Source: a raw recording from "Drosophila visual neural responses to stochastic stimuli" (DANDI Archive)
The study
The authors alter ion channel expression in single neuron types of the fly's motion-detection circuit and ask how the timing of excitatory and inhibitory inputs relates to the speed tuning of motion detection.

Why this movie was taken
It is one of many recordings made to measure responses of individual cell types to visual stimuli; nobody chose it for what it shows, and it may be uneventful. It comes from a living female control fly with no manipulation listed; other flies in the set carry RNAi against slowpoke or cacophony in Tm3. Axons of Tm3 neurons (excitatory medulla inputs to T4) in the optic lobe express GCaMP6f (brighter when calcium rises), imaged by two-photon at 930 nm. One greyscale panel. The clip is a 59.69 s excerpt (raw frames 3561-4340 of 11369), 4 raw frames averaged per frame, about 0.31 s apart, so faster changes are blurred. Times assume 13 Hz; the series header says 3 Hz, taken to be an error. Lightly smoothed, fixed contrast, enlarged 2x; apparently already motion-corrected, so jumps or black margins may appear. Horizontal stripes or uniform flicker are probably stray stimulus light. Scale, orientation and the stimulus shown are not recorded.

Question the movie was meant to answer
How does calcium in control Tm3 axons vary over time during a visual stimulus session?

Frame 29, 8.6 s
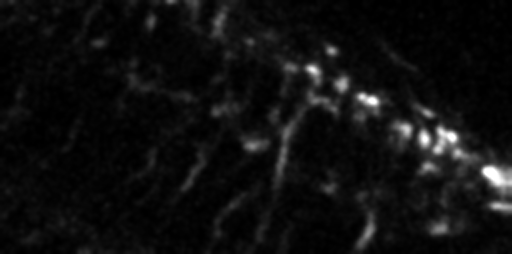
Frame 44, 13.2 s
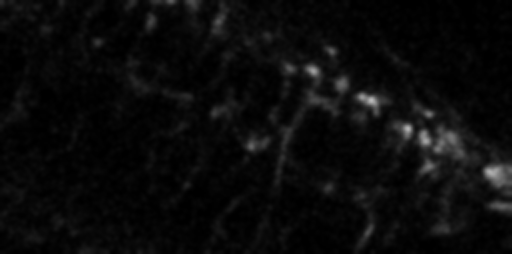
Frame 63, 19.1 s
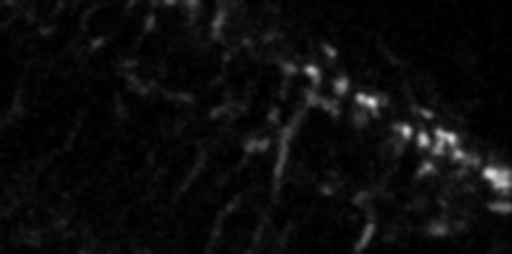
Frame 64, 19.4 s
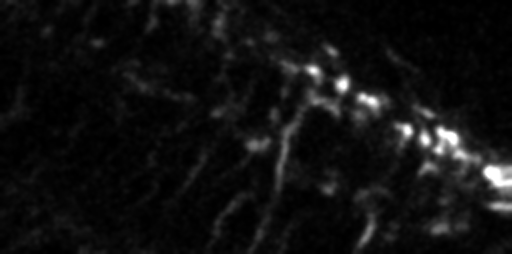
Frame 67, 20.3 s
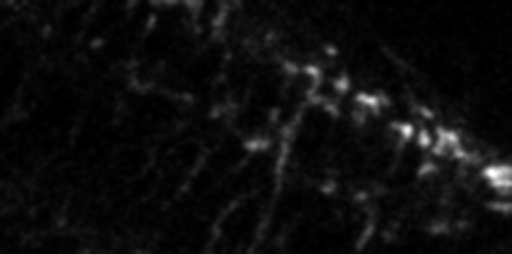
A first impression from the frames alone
Onset speed differs between cycles sampled at the same phase, so it is probably not a binning artefact. Frames: the first detectable lifts fall at displayed frames 27, 60, 92, 125, 157 and 190, spaced 33, 32, 33, 32 and 33 frames. A fixed period of about 32.5 frames would sample odd cycles at one phase and even cycles at the other. Within the odd set, the rise near 28.0 s is nearly complete in one frame, while those near 8.0 and 48.0 s take two or three frames and start on the fork side. Within the even set, 38.2 s is abrupt, while 18.2 s shows only a small lift before 18.5 s. Inference: time to strong calcium entry varies by a few tenths of a second although the cycle looks fixed. If the cycle is stimulus-timed, each epoch may open with different contrast, for example a random sequence starting bright or dark, or the cells may start in different states. The notes describe individual onsets but do not use the sampling phase to reject binning.

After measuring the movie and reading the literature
Random stimulus shapes most of each response
Fly Tm3 axons brighten with a different speed at each of six 10 s onsets; a second fly shows nearly the same later ups and downs, so a shared stimulus sequence probably sets most of this, although the exact start delay matched poorly between the two flies.

Tm3 cells carry brightness increases to the T4 motion detectors. In this control fly their axons brighten for about half of every 10 s. The first reader saw that some active periods start abruptly and others over two or three frames, and argued that frame averaging was not the reason.

Two limits come first. There was no stimulus log, so opening contrast could not be tested directly. And the start delay is not well shared with a second fly: at onset 157 the second fly rises about 1.3 displayed frames earlier, with no motion flag in that window, and only 1 of 4 half-rise times agrees within 0.2 frame.

The observation itself is right, in 6 of 6 onsets. Alternate onsets are sampled at the same phase, yet the first frame reaches 93% of the early maximum at frame 92 and only 21% and 7% at frames 27 and 157; at the other phase the values are 14%, 76% and 44%. A simulated fixed step averaged in the same way gives identical rises within a phase. Drift, saturation and repeated frames do not account for it. Averaging blurs the rises, and the excerpt gives only three onsets per phase.

The cause is partly resolved by rec_15982510, another control fly whose clip covers some of the same raw frame numbers. The two traces follow each other: high-passed correlation 0.79-0.85 at the true offset, for every mask and filter tried, against 0.38 at most for offsets more than two frames away. With the opening frames left out, all 3 of 3 shared epochs correlate (0.76, 0.92, 0.77), and the true offset is best in 27 of 27 regions of the main fly. Such agreement between animals needs a stimulus sequence replayed identically, as the dataset title, 'stochastic stimuli', suggests.

For the onsets alone the evidence is weaker. Seven-frame shapes match their own counterparts in 3 of 3 onsets, but some margins are tiny, and with four frames only 1 or 2 of 3 match in the column direction. Steps as large as the abrupt onsets also occur in mid-epoch, so an abrupt start needs no special mechanism. The fork group leads the right group in 6 of 6 cycles, and correlation falls with distance, which fits different receptive-field positions but was not tested.

So, for these two flies, a shared stimulus very probably drives the response within epochs and probably, at about 70%, most of the difference in onset speed. A fly- or column-specific delay remains possible. The source paper could not be opened. Tm3 as a fast band-pass cell, with a response time course that depends on stimulus context, is already in print. The finding is real but expected.

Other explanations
1. Fly- or column-specific start: different receptive-field positions on a spatially structured stimulus, or different cell state. About 20% as main cause of onset latency. For: the second fly's delays differ, especially at 157; fork leads right in 6 of 6 cycles; correlation between ROIs falls from median 0.66 (under 60 px) to 0.22 (over 180 px). Against: 7-frame shapes match (3 of 3); pre-onset signal within 0.7 SD of baseline in 5 of 6 cycles (frame 27 +1.9 SD). Receptive-field position is still stimulus-driven; intrinsic state is the smaller part.
2. Stimulus start jitters between epochs. About 7%. For: shared jitter would also match across flies; response ends also vary from 2.25 to 4.75 frames after the grid. Against: near-constant period. Not excluded without the log.
3. Binning and sampling phase alone: under 1%; same-parity simulation gives identical rises.
4. Stray light or motion in the main movie: about 2%. Corner rises 1.72 to 1.86 levels, r = 0.45 in active periods, far below the axon change of tens of levels. Motion does damage the second movie: 15 flagged frames.

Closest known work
Nearest: PMC10256145 (passages opened): Tm3 axon terminals, GCaMP6f, M10; white noise for receptive fields, and response time course shown to depend on the surround. Same cell, indicator and stimulus-dependent kinetics; differs in designed luminance steps rather than openings of random epochs.
PMC7069908 (passages opened): review; white noise shows Tm3 is fast band-pass, which predicts a rise that follows the contrast sequence; does not treat onset by epoch.
PMC13211874 and PMC8371135, passages opened: ternary noise in other cell types. PMC11450186, passages opened: Tm1/Tm9 gain, little relevance.
Left as new: only the dataset-specific fact that two control flies share the sequence frame for frame.

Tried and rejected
Stray-light corner as a stimulus log: modulation too weak (a first attempt failed on an indexing error).
rec_15982444 as replicate: no overlap, and full-shape r with its first two epochs was inconsistent (0.88, 0.17).
Parity-only explanation: rejected by simulation.
Earlier epoch correlations (0.49, 0.89, 0.86), which included motion-damaged frames and linear detrending, gave high chance values for mismatched epochs (up to 0.79 with rec_15982510); sliding-offset tests were used instead.
My first draft called distant ROIs uncorrelated: that came from one ROI only; the median over 67 pairs beyond 180 px is 0.22.
My first draft treated onset matching as decisive; column margins and the start-delay comparison do not support that.

